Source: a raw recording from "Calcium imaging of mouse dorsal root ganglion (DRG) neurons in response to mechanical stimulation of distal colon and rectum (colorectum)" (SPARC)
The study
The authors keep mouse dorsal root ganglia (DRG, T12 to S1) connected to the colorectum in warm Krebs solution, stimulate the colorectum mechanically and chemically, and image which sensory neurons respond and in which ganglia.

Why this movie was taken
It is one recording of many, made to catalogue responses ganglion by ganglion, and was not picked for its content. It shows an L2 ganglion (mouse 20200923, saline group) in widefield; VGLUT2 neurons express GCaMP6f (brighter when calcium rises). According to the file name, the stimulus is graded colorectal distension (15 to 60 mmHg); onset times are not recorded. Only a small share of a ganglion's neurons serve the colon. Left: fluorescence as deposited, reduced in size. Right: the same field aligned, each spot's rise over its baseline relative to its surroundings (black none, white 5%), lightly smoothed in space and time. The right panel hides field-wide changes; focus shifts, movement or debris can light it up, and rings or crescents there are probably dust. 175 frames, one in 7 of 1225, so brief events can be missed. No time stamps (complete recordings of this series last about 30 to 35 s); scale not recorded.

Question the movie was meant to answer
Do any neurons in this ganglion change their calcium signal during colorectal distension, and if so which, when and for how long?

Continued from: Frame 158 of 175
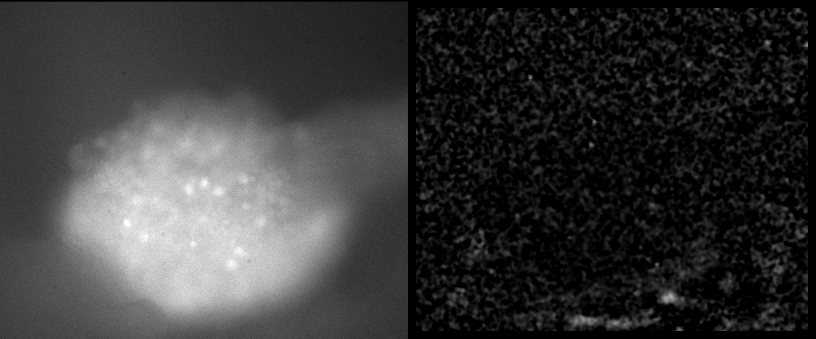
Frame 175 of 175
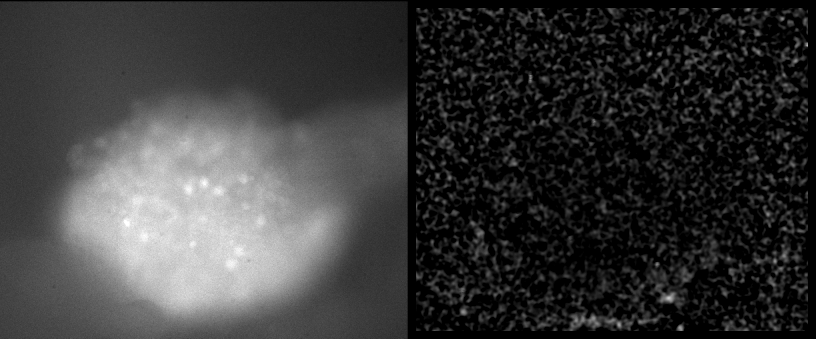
The ganglion ends the recording quiet and without another shift: over the last 3 s or so, assuming the usual recording length, no resolved soma rises. The compact patch on the lower edge persists beside the marginal band, only slightly weaker at the end, when noise grows because smoothing has fewer frames to average. Sustained firing could hold a plateau this long, but a lasting change at the tissue surface explains so steady a patch better.

Across the movie, the tissue shifted and returned four times, each time further, yet no bright soma gave a convincing calcium response. The lower of the paired bright somata glowed, but its signal scaled with displacement and vanished with it. The small spot below the central trio rose by about 2% during the first pull, was weaker in the second and faded during the third, so it is not explained by position, but neither does it behave like a graded stretch response. Colonic afferents may be absent or silent here, or too deep, weak or brief to detect, so this quiet does not show that the ganglion is insensitive to distension.

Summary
This L2 ganglion holds sensory cell bodies; those serving the colorectum would probably reach it through the lumbar splanchnic nerves, whose colorectal cell bodies are usually placed in T10 to L1 (PMC6288476), so few may lie here. Stretch should depolarize endings in the gut wall, and spikes invading the soma should admit calcium and brighten GCaMP6f. Here the tissue moved, but no bright soma responded convincingly. Times assume about 32 s in all.

The ganglion shifted four times, at about 1.5, 7.3, 13.3 and 19.2 s, returning near 6, 12, 18 and 24 s. From its starting place it moved by about a third, over a half, nearly one and slightly more than one bright soma's width. The margin band marks the rest position. The central trio dimmed with each larger shift while somata in the lower half brightened. After 24 s only edge signals remained, including one patch where a dark smudge on the surface had gone.

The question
No neuron can be assigned a distension response. Frames 40, 97 and 129 show patches at or beyond the ganglion's lower edge; frame 175 shows the outer ones gone. The lower of the paired somata glowed in proportion to the shift, about 0.4, 0.7, 0.9 and 1.4%, and fell with the tissue at frames 97 and 130. Its neighbours rose too, so focus explains it. One small spot below the trio does not follow position: it climbed to about 2% in the first shift (frames 10 to 34), fell a few tenths of a second after release, flickered up to about 1.5% until frame 73 and was gone by the fourth. It lies on no clear soma. Brief artificial rises of 3% added to 40 resolved somata were all recoverable, and plateaus of 2% nearly all, but 1% bursts were not. The movie thus excludes large responses in these cells, but not weak, brief, deep or field-wide ones.

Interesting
1. The ganglion probably reports gut stretch mechanically. Four equal pulls of growing size match the 15, 30, 45 and 60 mmHg, 5 s steps of a related preparation (PMC6513768). A companion recording of this ganglion at another focus shows the same four shifts at the same times; another ganglion's distension recording also shows growing shifts, while a mucosal-shear recording shows none. Confidence is high for the movement, fairly high for distension as its cause. Pressure logging and a slackened nerve would test it.

2. Movement can mimic tuning. At the companion focus the central trio brightens by 1 to 2% in the largest shift, whereas here it dims by as much, so its changes are optical. Confidence is high. A volumetric or calcium-insensitive reference would separate focus from firing.

3. The small spot could be a dim neuron with low-rate firing, or a particle on the tissue. It rides with the cells while dust slips past, which excludes dust on the optics. Confidence that it is neuronal is low, because larger pulls did not drive it. Full-rate traces, repeated steps and a final potassium challenge would decide; retrograde colonic labelling would show whether any cell here serves the gut.

